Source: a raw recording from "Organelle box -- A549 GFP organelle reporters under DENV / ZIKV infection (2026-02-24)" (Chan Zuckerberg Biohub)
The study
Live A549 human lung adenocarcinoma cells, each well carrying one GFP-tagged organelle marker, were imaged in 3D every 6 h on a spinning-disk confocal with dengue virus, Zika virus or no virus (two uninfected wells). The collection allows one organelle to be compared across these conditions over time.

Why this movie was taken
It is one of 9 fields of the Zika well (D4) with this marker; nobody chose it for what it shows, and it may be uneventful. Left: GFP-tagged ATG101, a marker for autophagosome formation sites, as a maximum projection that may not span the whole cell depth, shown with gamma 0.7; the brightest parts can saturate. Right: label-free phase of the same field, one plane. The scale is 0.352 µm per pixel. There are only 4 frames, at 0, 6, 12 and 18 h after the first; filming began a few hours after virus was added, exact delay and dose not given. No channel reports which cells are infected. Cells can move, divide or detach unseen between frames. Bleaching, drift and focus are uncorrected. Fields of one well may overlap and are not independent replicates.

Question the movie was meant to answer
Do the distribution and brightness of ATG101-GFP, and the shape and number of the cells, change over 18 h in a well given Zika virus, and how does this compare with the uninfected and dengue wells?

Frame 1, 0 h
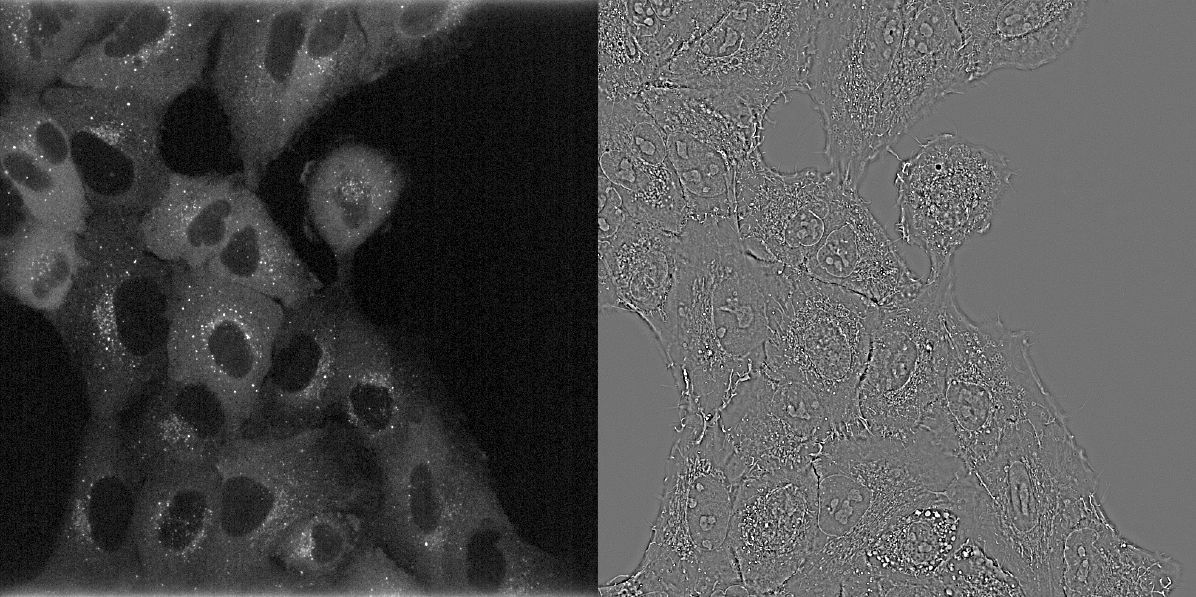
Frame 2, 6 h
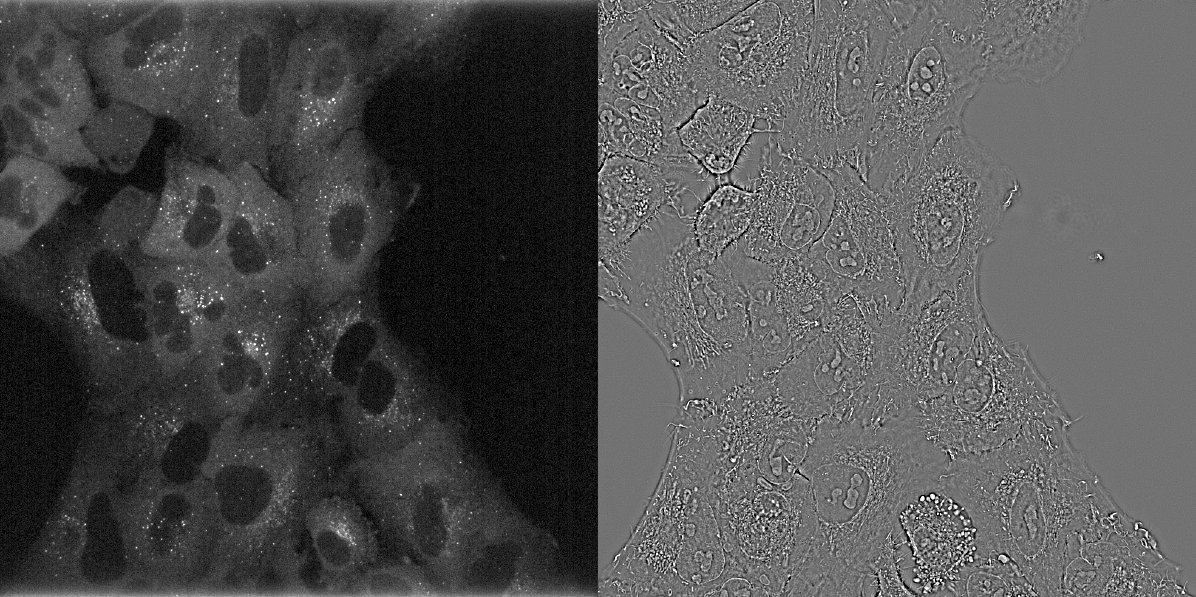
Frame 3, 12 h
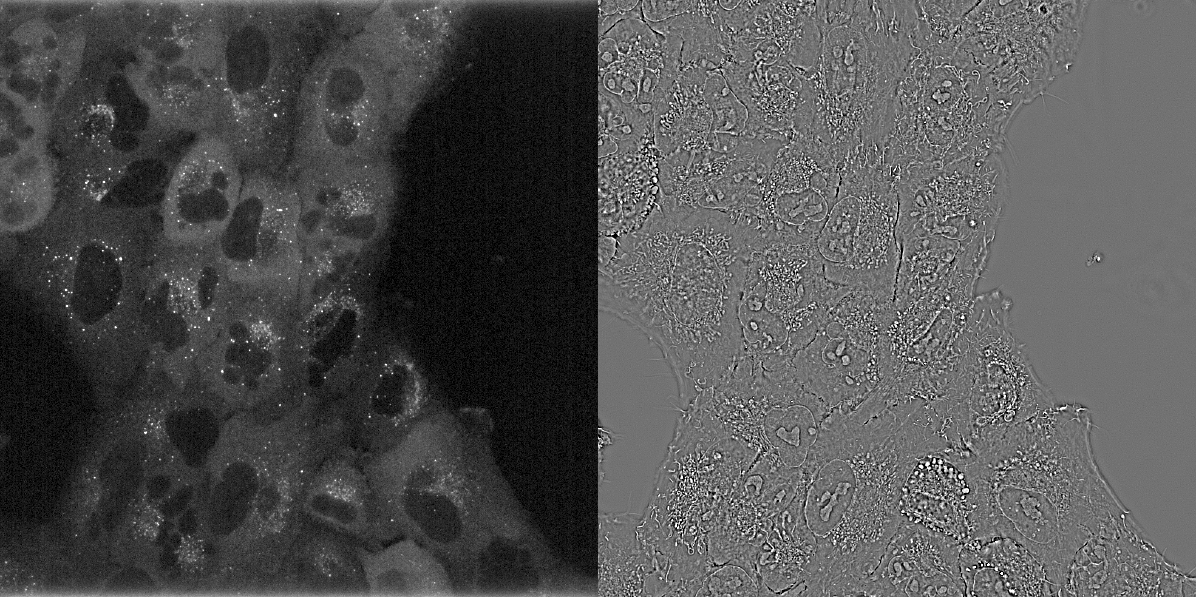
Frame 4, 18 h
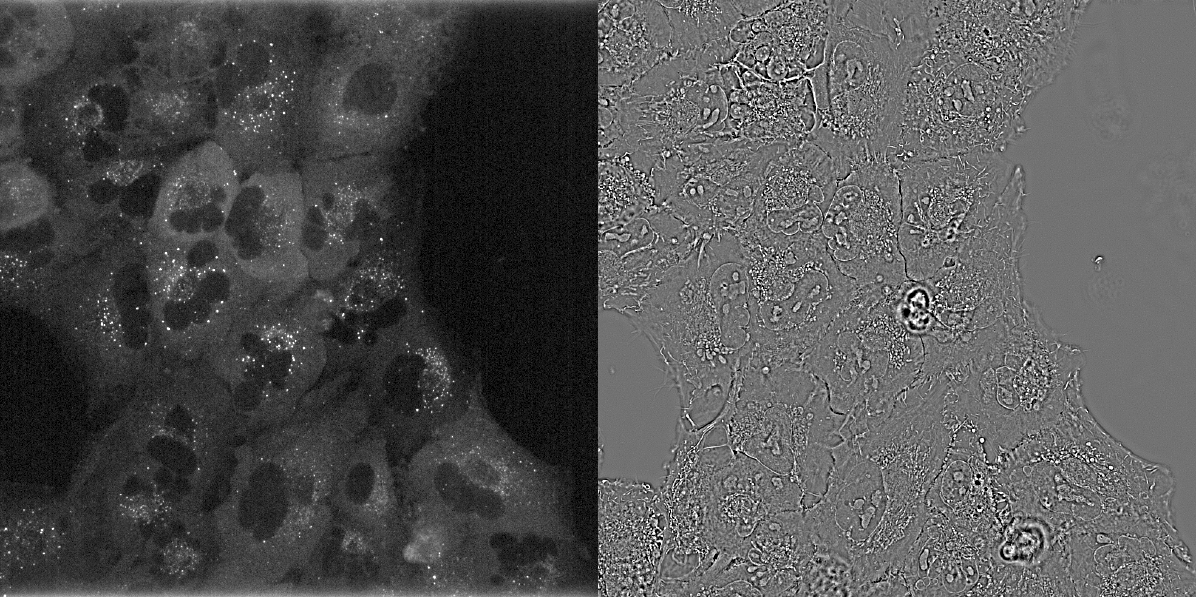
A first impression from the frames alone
ATG101 puncta outline a GFP-poor juxtanuclear zone, going from an arc to a nearly closed ring. Seen: in the upper daughter, puncta arch over a mottled GFP-poor zone in the nuclear hollow at 12 h and nearly enclose it at 18 h. The lower-right margin cell has a similar oval bordered by puncta. Both the soluble haze and the puncta are reduced in the core. Inference: a packed membrane compartment could exclude cytosol and leave ULK1-complex sites only on its surface. If the compartment is viral ER, autophagy initiation may be confined to its rim. A vacuole, an engulfed body or a Golgi–centrosome region could look alike, and an uninfected field holds at least one such zone.

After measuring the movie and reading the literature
Autophagy-start dots border some zones in Zika well
In 11 of 66 clusters of autophagy-start dots sampled at 18 h from one Zika well, against 0 of 38 from uninfected wells, the dots bordered a cytosol-poor zone beside the nucleus that looks like the known Zika replication compartment, though no viral stain tests this.

Three tests decide the interpretation and none can be run here: a viral stain, ER and Golgi-centrosome markers, and the z-stack. The zone's identity and any shell of puncta are therefore untested.

What is seen is narrower than the first report. Both flagged cells contain a juxtanuclear zone whose soluble ATG101-GFP lies below its surroundings and above nuclear level; phase shows fine texture fringed by granules. Puncta are strongly depleted in the lower-right core but only about two-fold in the upper. The arc-to-ring change is supported by sector count in one of two cells (lower-right 6 to 10 of 12; upper 10 and 10). The presumed sister's nuclear-side mass is filled with puncta, against a general rule.

The pattern recurs in a minority of clusters. I shuffled tiles cut around puncta clusters and scored rings before decoding. Strict rings: Zika 0/36 at 0 h, 4/30 at 12 h, 11/66 at 18 h; uninfected 1/87 over all times; dengue 0/50. Without the flagged cells, Zika is 3/29 and 9/64. The scoring was only partly blind because I had seen the fields. Pass 1 alone gave 9/36 versus 0/24 at 18 h (p=0.008); pass 2 alone 6/60 versus 1/42 (p=0.23). Tiles share fields and perhaps cells, and there is one Zika well, so p values are descriptive. An automated detector did not confirm specificity: per punctum, one uninfected field at 0 h scored as high as late Zika.

The best inference, about 65%, is the known Zika replication compartment. The nearest paper opened, PMC8699624, reports a toroidal viroplasm beside a bean-shaped nucleus in SNB19 cells, in 23% of infected cells at 12 h and 79% at 24 h, slower in dengue. PMC13288479 describes a one-sided, vimentin-caged cluster in Zika-infected A549 cells. Size agrees with PMC10754076. A Golgi-centrosome area, vacuole, lobed nucleus or aggresome remains possible in individual cells, and a well effect unrelated to virus cannot be ruled out.

Maximum projection could have shaped the picture: puncta from different depths can look like a border, and puncta above or below can fill a hollow. It does not easily explain the difference between conditions, since all movies were projected alike. Six-hour gaps prevent continuous tracking, so cell identity between frames is inferred.

New, if confirmed, would be only the ATG101 border; my searches did not find it in print. Whether initiation happens on the rim, or existing puncta are merely pushed aside, is open.

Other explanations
1. Golgi-centrosome area without virus: 0.15. For: puncta cluster there in every condition; the Golgi and centrosome also join the Zika viroplasm, so the two overlap. Against: 86 of 87 uninfected clusters were not strict rings. Untested: GM130, pericentrin.
2. Vacuole, engulfed body or neighbouring cell: 0.08. Against: core haze and fine texture. Not excluded cell by cell.
3. Aggresome separate from viral membranes: 0.05. Aggresome formation with clustered replication vesicles is reported in Zika-infected A549, so it may be the same structure.
4. Projection over a thin or lobed nucleus: 0.07. Against for the two flagged zones: core haze 1.7-3.5 times nuclear. Could explain some scored tiles, including the uninfected one.
Difference between wells unrelated to virus cannot be separated from infection: one Zika well. Crowding alone is a poor account, since the main field is no fuller at 18 h (area 0.75) than the uninfected ones (0.78, 0.88), though the other two Zika fields are (0.96, 1.00).

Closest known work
Nearest: PMC8699624 (opened, passages). Same: compartment beside a concave bean-shaped nucleus, 12-24 h, slower in dengue. Differs: fixed SNB19 cells, ER and viral stains, no ATG101 in passages read. Left as new: only the ATG101 border around a zone of this kind in live A549 cells.
PMC13288479 (opened, passages): one-sided replication vesicles in a vimentin cage, Zika-infected A549, same cell line; no ATG101 in passages read.
PMC13517270 (opened, passages): NS3 alone makes a similar compartment with Golgi at surface or core; no ATG101 in passages read.
PMC10754076 (opened, passages): ER gathers live into perinuclear compartments of 50-300 µm²; no ULK1-complex marker in passages read.
PMC8435300 (opened, passages): electron microscopy; in one glioblastoma line mitochondria surround Zika factories, a parallel for organelle exclusion.
PMC9640912 (opened, passages): live ER reporter in dengue.
PMC9667116 (not opened; abstract): Zika activates AMPK-ULK1 lipophagy in Huh7; no ring in the abstract.

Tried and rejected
Automated annulus detectors: the first fired on noise. The stricter one gave 29, 32, 35 hits at 18 h in Zika fields versus 14, 10 (uninfected) and 16 (dengue). Divided by puncta counts from a check that is about 34, 33, 30 per 1000 puncta versus 19, 15 and 19; but one uninfected field at 0 h reached about 32 (15 hits, 463 puncta), as high as late Zika, so the detector is not specific and does not confirm the eye scoring.
Baseline puncta numbers already differ at 0 h (Zika 713-872, uninfected 463-638, dengue 720), so total puncta are not used as a Zika effect.
Rejected: complete exclusion of puncta, and a shared arc-to-ring progression. Not used: the two uninfected tiles in a check, not chosen on puncta clusters.
Loose scoring, both passes: Zika 18 h 21/66, 12 h 6/30, 0 h 0/36; uninfected 1/87; dengue 2/50.

